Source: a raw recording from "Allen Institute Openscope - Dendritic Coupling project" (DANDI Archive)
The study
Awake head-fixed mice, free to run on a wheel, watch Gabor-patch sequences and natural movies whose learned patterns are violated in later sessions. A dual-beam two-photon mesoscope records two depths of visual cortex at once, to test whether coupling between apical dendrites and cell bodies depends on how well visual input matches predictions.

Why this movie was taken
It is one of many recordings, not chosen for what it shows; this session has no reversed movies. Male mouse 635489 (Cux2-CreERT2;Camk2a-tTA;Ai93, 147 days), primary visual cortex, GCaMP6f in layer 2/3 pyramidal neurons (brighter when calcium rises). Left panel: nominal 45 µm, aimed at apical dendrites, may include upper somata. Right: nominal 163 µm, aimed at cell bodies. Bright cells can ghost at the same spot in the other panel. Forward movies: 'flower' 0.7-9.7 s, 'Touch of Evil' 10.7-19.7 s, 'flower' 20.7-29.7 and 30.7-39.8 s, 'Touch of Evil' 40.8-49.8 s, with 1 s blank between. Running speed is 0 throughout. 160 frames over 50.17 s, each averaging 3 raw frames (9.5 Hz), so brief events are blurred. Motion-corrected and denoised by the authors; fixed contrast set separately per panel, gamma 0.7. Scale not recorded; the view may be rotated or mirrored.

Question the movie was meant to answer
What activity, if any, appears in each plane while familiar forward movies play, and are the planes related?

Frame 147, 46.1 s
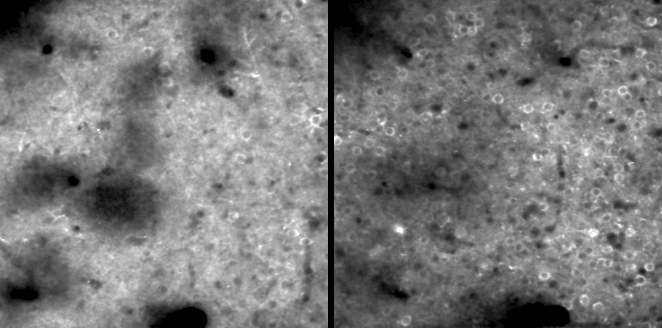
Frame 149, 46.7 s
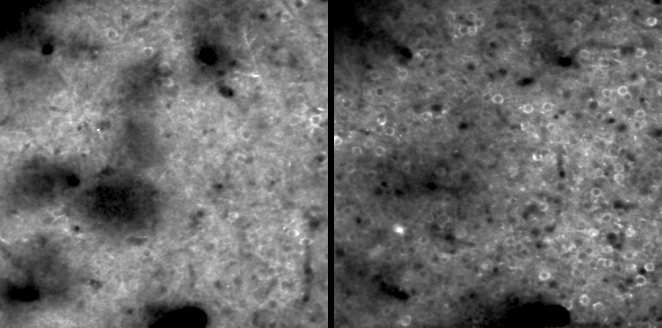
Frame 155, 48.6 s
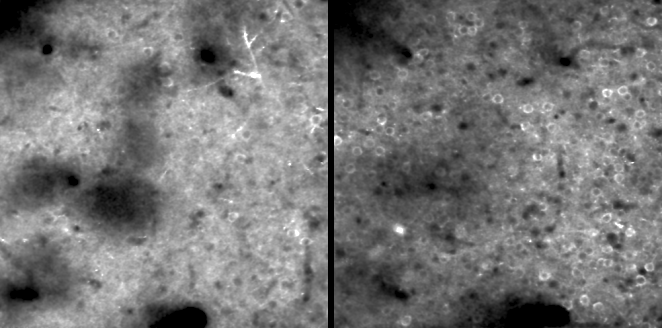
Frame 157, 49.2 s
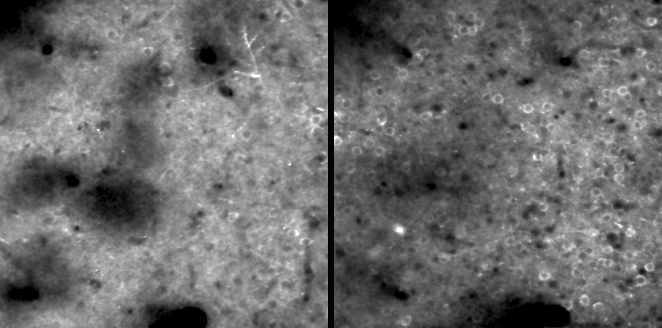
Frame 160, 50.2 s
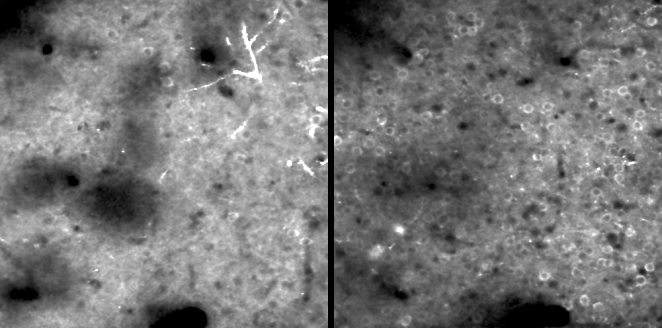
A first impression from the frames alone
A superficial tree fires twice within about 1.5 s, and the second event recruits many segments barely visible in the first. Seen: at 48.6 s the node, the fork, a thin extension and one oblique segment light. At 49.9 to 50.2 s these saturate, and thick segments at the field edge, beside the ringed edge soma and further below light with them, as do the short slanting segment and its deep puncta. Known: back-propagating bursts and regenerative dendritic events can both load many branches. Inference: either one tuft passes from a partial to a global event, or a larger event lifts the same branches above the neuropil, or several neurons are co-driven. The summary notes that several of these segments also fire together in a later recording, which favours a stable unit. No soma is identified, and the movie stops during the event.

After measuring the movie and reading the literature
Dendrite fires twice; some branches join only second
A branched dendrite near the surface of one mouse's visual cortex lit up twice within 1.6 seconds; most of the edge pieces that seemed to join the second flash behave as a separate unit, but three thin pieces of the dendrite's own group barely lit the first time and strongly the second.

First, what cannot be settled. The decisive tests, tracing the tree in a z-stack and reading raw traces beyond the clip, could not be run. No soma was identified. Everything rests on one tree in one mouse.

The tree beside the vessel does fire twice. It peaks at frame 155, decays, and rises again at frames 159-160, where the clip ends and a third of its pixels clip.

The pieces said to be recruited in the second event are of two kinds. The thick edge and lower pieces, set B (5 segments), fired on their own at frame 153 and were decaying when the tree fired. Fifteen days later in the same field, 4 of 4 tree onsets had no B response and the single B onset had no tree response. A and B correlate at -0.03 there, against 0.89 within each. This separates two units; that they are two neurons is inference. Against independence, 2 of 3 tree onsets in the main movie coincide with B, more than any circular shift gives. Shared drive, or occasional coupling within one neuron, remains possible.

Set A moves with the tree across days. Five of its eight segments clearly rise in the first event. The other three, the thin left extension and two small perivascular pieces, rise by only 26-30 units, then by 113-201 in the second, while the trunk goes from 184 to 253. Masks drawn from the other recording and restricted to unclipped pixels give the same order. So the first reader's recruitment holds for these three, and one scale factor does not describe the tree. The three also ramp slowly before the first event, which may point to focus or denoising.

In the later recording the extension again varies: it falls by 43 at frame 60 while the trunk rises by 428, though ROI 5 rises fully. That is branch-to-branch variation, but not the same weak-then-strong order. Quiet texture between frames 56 and 60 matches less well than in about 90% of equal-lag pairs, so a small focus change is not excluded.

Processing could have contributed. Frames average three raw frames, so order finer than 0.3 s is lost. The authors' denoising may blend neighbouring times, and the 50 s excerpt made A and B look like one unit (whole-clip correlation 0.80). Display clipping does not explain the frame 159 ratios.

The nearest opened paper, PMC6974354, reports tuft-wide events with rare, small branch-specific ones in V1 layer 5. PMC8979587 gives a possible mechanism in layer 2/3: branches that fail to respond to single back-propagating spikes but mostly respond to bursts. What is left as new is a single in vivo layer 2/3 example whose cause is untested.

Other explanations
1. A and B are one neuron with branches that sometimes fire apart (about 15-20%). For: 2 of 3 main-movie A onsets coincide with B, beyond all shifts. Against: 0 of 4 A onsets and 0 of 1 B onset coincide in rec_15984230.

2. Uniform scaling of A. Disfavoured: ratios run 1.3-7.9 (1.6-7.5 with independent masks).

3. Focus change. Not excluded. For: extension, ROI 5 and ROI 8 ramp slowly before the event; in rec_15984230 quiet texture match between frames 56 and 60 is at the 9th (extension) and 13th (trunk) percentile of equal-lag pairs. Against: not exceptional, and zero in-plane shift.

4. Clipping, indicator saturation or denoiser mixing. Clipping cannot explain the frame 159/155 ratios in unclipped pixels; the others are not excluded.

5. Another neuron's process overlies the extension. Not excluded; in rec_15984230 the extension is continuous with the tree and correlates at 0.86.

6. Deep-plane crosstalk as source. Disfavoured: the deep signal lies at the tree's own positions.

7. The superficial soma beyond the extension owns the tree. Disfavoured: it peaks at 98-106 with the tree silent.

8. B belongs to the ringed edge soma. Not tested.

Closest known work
NEAREST: PMC6974354 (opened, selected passages). V1 layer 5 tufts: branches of one neuron correlate at about 0.92, an example branch of another neuron at 0.13; branch-specific events are rare and limited to the smallest events. Same: tuft-wide co-activity, a separable neighbour, and smaller events being less complete. Differs: layer 5, reconstructed neurons. Left as new: only this layer 2/3 example, with three thin segments changing weight between events.

PMC8979587 (opened, selected passages): in layer 2/3 cells, back-propagating spikes fail to raise calcium in some branches while sisters respond; in most of these, bursts of 5 spikes do. Same: a possible mechanism for weak pieces joining a larger event. Differs: electrical recordings of identified cells.

PMC6821494 (opened, opening passages): most dendritic transients in motor cortex coincide with global events, task signals compartmentalised by branch. Different area.

PMC7001879 (opened, selected passages): layer 1 dendrites; warns that a putative tree may be two synchronised neurons, as A and B looked here.

PMC10192216 (opened, selected passages): suggests ROIs correlated above 0.8 could be merged; A-B was 0.80 in this clip, borderline. Different dataset.

PMC10860604 (opened, selected passages): segments tracked over days; the passages read show no single-tree event analysis.

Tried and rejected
- My first claim that all set A branches already rise at frame 155: withdrawn for ROIs 5, 8 and 10.
- A and B as independent in the main movie: rejected by circular shifts.
- Deep-plane soma search: found the tree's ghost and no separate soma; main-movie maps are dominated by the last frames.
- Left superficial soma as owner of the tree.
- In-plane motion: zero shift.
- Unsupervised clustering: A (6 segments) and B (4) separate in rec_15984230, but one merged unit of 11 in the main movie; none in the other two.
- Not runnable here: z-stack tracing, raw undenoised data, frames after the clip end.

